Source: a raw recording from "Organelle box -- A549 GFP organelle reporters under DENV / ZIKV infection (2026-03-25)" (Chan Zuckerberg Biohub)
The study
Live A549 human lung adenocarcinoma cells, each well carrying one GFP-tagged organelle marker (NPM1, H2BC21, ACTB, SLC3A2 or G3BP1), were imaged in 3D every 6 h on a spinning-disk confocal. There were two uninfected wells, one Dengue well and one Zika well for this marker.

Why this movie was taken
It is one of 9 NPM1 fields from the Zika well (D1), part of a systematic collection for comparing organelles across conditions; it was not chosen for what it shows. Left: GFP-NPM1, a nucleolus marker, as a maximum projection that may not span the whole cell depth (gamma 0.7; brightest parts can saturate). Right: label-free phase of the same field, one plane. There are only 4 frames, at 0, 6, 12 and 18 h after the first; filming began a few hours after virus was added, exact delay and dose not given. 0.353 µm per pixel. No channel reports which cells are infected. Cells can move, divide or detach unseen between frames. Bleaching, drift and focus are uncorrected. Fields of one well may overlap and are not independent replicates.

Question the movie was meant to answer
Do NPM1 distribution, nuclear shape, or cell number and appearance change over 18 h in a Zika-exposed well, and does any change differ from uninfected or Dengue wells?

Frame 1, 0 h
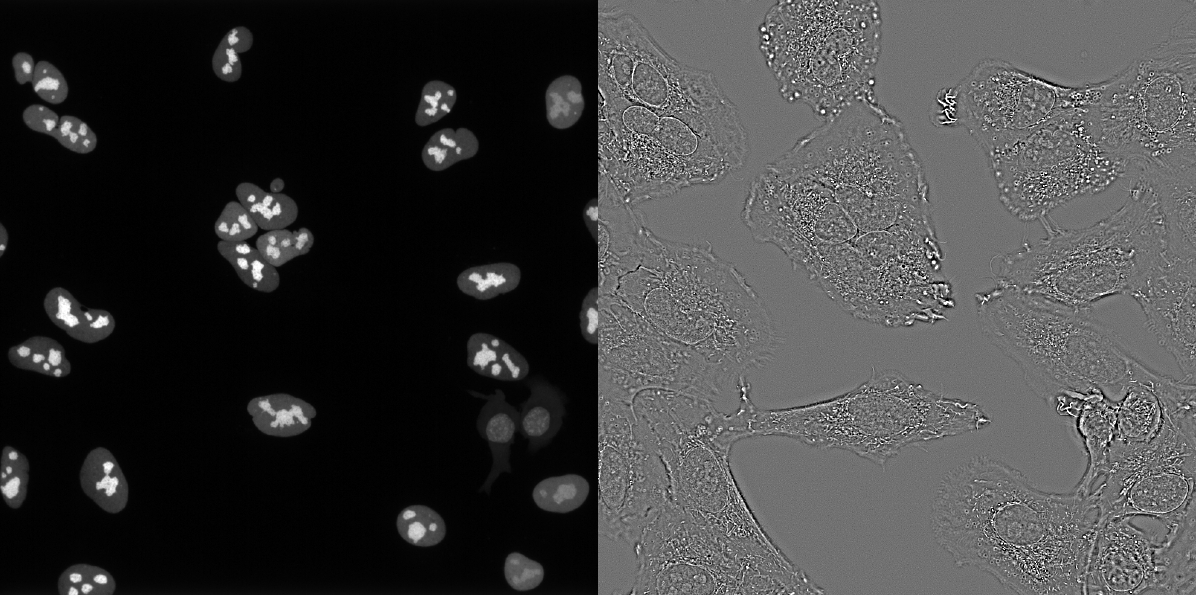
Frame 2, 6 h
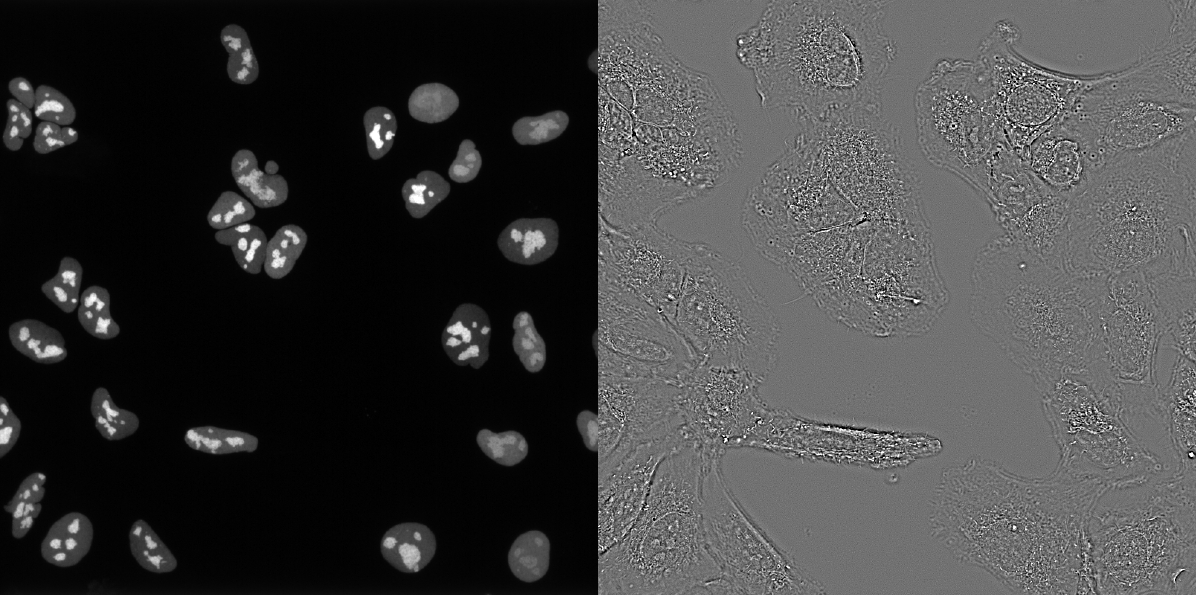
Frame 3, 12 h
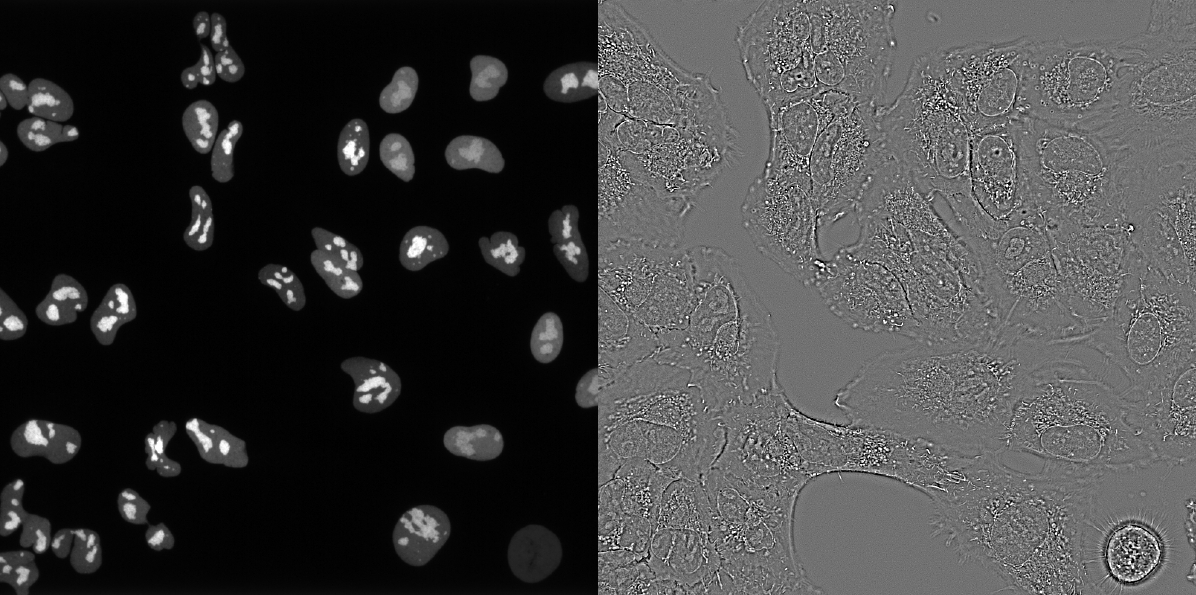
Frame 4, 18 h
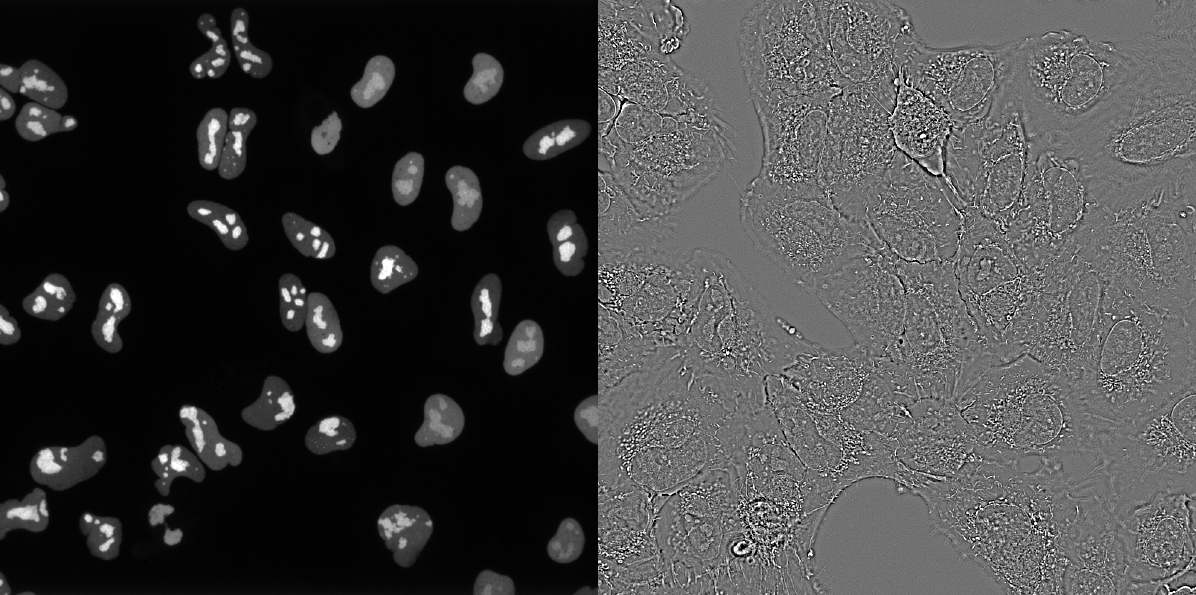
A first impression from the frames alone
Small NPM1 satellite bodies collect around a compact main nucleolus, in one case before probable collapse. In the close-up, these two nuclei have a dense, bright central NPM1 body with few small bodies at 6 h, but several separate round dots at 12 h. The lower nucleus keeps its satellites at 18 h. The upper one is the most likely precursor of the contracted cell that has only diffuse nuclear NPM1 at 18 h. Most neighbours show few such dots. Known: small NPM1 bodies occur after mitosis as prenucleolar material and also when nucleoli are remodelled under stress. Persistence over 6 h in a nucleus with a mature nucleolus fits recent mitosis poorly. Inference: nucleoli may be rounding up and shedding droplets, sometimes before NPM1 is lost. Only two nuclei, and one identity is uncertain.

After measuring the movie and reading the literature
Small stable NPM1 dots beside the nucleolus
In one Zika-exposed field, seven nuclei carried two or more tiny extra dots of the nucleolar protein NPM1; in two of the four that could be tested the dots kept their places for six hours or more, and dots did not reliably foretell cell collapse.

What could not be tested comes first: which cells are infected, what the dots contain, and whether they join the main nucleolus outside the projection. Any Zika effect is a lead only.

The observation holds. Two neighbouring nuclei show tiny, unsaturated NPM1 dots around a large compact nucleolus. In the upper one they arise between 6 and 12 h; in the lower one faint dots are present at 6 h and brighter at 12 h. They are near the resolution limit.

The informative behaviour is stability. I aligned each nucleus by its outline and main nucleolus, ignoring the dots. In the lower nucleus all six dots matched between 12 and 18 h, on average 0.5 µm apart, better than all 2000 random layouts, with brightness r = 0.95; four dots also matched from 6 to 12 h. A second nucleus with two dots matched too (p = 0.0005). Two others did not; they changed shape and the alignment reached or neared its limits (34). So stability is seen in 2 of 4 testable nuclei. Two earlier, weaker fits were inconclusive or hand-fed (14, 19). Stable layout argues against dots drifting and merging in those nuclei. That chromatin holds them is inference, consistent with a published model (30).

Across fields, nuclei with two or more dots at 12-18 h numbered 11/50 nucleus-frames here (seven nuclei), 2/34 in another Zika field, 1/104 in three uninfected fields and 0/52 in one Dengue field (14, 33). Synthetic dots were recovered at 87-96% everywhere and sharpness was alike (25). Against a Zika effect: this field was chosen for its dots, the other Zika field alone gives p = 0.08, there is one Zika well, dotted nuclei also occur at 0 h elsewhere, and the detector was not tuned blind.

Dots do not reliably precede collapse. One of five dotted nuclei at 12 h, the upper one, links to the contracted cell with diffuse NPM1; four of five kept their nucleoli. Of 20 undotted nuclei 15 kept theirs and five could not be linked (33). A second contracted pair appears to follow undotted nuclei (15, by eye). A dotted nucleus in the other Zika field was linked to a low-contrast one, perhaps wrongly (33). A weak link cannot be excluded.

The record reports no result (2). NPM1 foci outside the nucleolus are a listed form of nucleolar stress (32); published Zika work in neural cells describes NPM1 loss and unchanged or fewer nucleoli (20). What is left as new is small: individual foci followed for 6-12 h in two live nuclei. Projection could hide connections in depth, but is unlikely to produce the same isolated layout in successive frames.

The decisive check is a blind count in all 36 fields' z-stacks with infection labelled, and short-interval imaging with UBF or rDNA. Two unopened folders beyond the movie limit were not used.

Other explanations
1. Ordinary field, clonal or sister-cell variation (about 28%). For: adjacent similar pair; weak repeat; dots occur in control nuclei. Against: 11/50 vs 1/156 late nucleus-frames in four non-Zika fields, but these are few wells.
2. Post-mitotic material (about 7% for the two nuclei). For: 6 h gaps; may fit other dotted nuclei. Against: both are followed by eye as single nuclei with mature nucleoli; the lower keeps dots 6-18 h (34).
3. Connected lobes outside the projection, or projection/focus effects (about 8%). For: depth may be incomplete, z-stack not available. Against: isolated peaks, same layout in successive frames, matching sharpness and recovery (25, 34).
4. Dots shed as droplets that precede collapse (about 7%). For: 1 of 5 dotted collapsed vs 0 of 15 linked undotted; in ZIKV_5 the one dotted 12 h nucleus was linked to a low-contrast one, though possibly to a different cell. Against: 4 of 5 kept; contracted pair without dots.
5. Viral cause, e.g. capsid-driven nucleolar stress: a possible cause of the best explanation; not testable here.

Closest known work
Nearest: PMC6551681 (opened, passages), review; Table 1 lists NPM1 spots/foci outside the nucleolus in nucleolar stress. Same morphology class. Left as new: persistence of individual foci for 6-12 h in live A549 nuclei, in 2 nuclei.
PMC5709411 (opened, passages, 20): Zika in neural cells lowers nucleolar NPM1; nucleolar number unchanged, or reduced in neurons with MR766. Same virus and marker; no added foci in passages read.
PMC8613291 (opened, passages, 30): model of chromatin retarding nucleolar coalescence; consistent with stable foci; simulation.
PMC2446407 (opened, passages, 29): about 27% of HeLa nuclei have extranucleolar rDNA, a possible ordinary seed.
PMC8015717 (opened, passages, 28): nucleolar territories tethered to chromosomes.
PMC5133708 (abstract only): stress moves NPM1 to the nucleoplasm.

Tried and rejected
First detector (9) counted nuclear edges; second (10) scored cytoplasmic dots of dim cells and lobes (11); replaced by a strict detector (12). It was revised after viewing hits in all conditions, so counting was not blind; three thresholds kept the ranking (25). Fisher values in 12 treat nuclei as independent and include the discovery field; not relied on. The first registration was inconclusive (14); the second used hand-entered dots (19); the third, independent of dots, is the one relied on (34), with four nuclei tested and two failing; the upper nucleus had too few dots at 6 h. Two further 18 h dotted nuclei were not tested for persistence. ZIKV_5's low-contrast link is ambiguous (33). Folders other4 and other8 were already in /data and exceed the five-movie limit: I listed their file names (11) but read no images. Thus ZIKV_2, ZIKV_6, uninfected2_5 and DENV_4 are untested, as are z-stacks, infection state and dot composition.

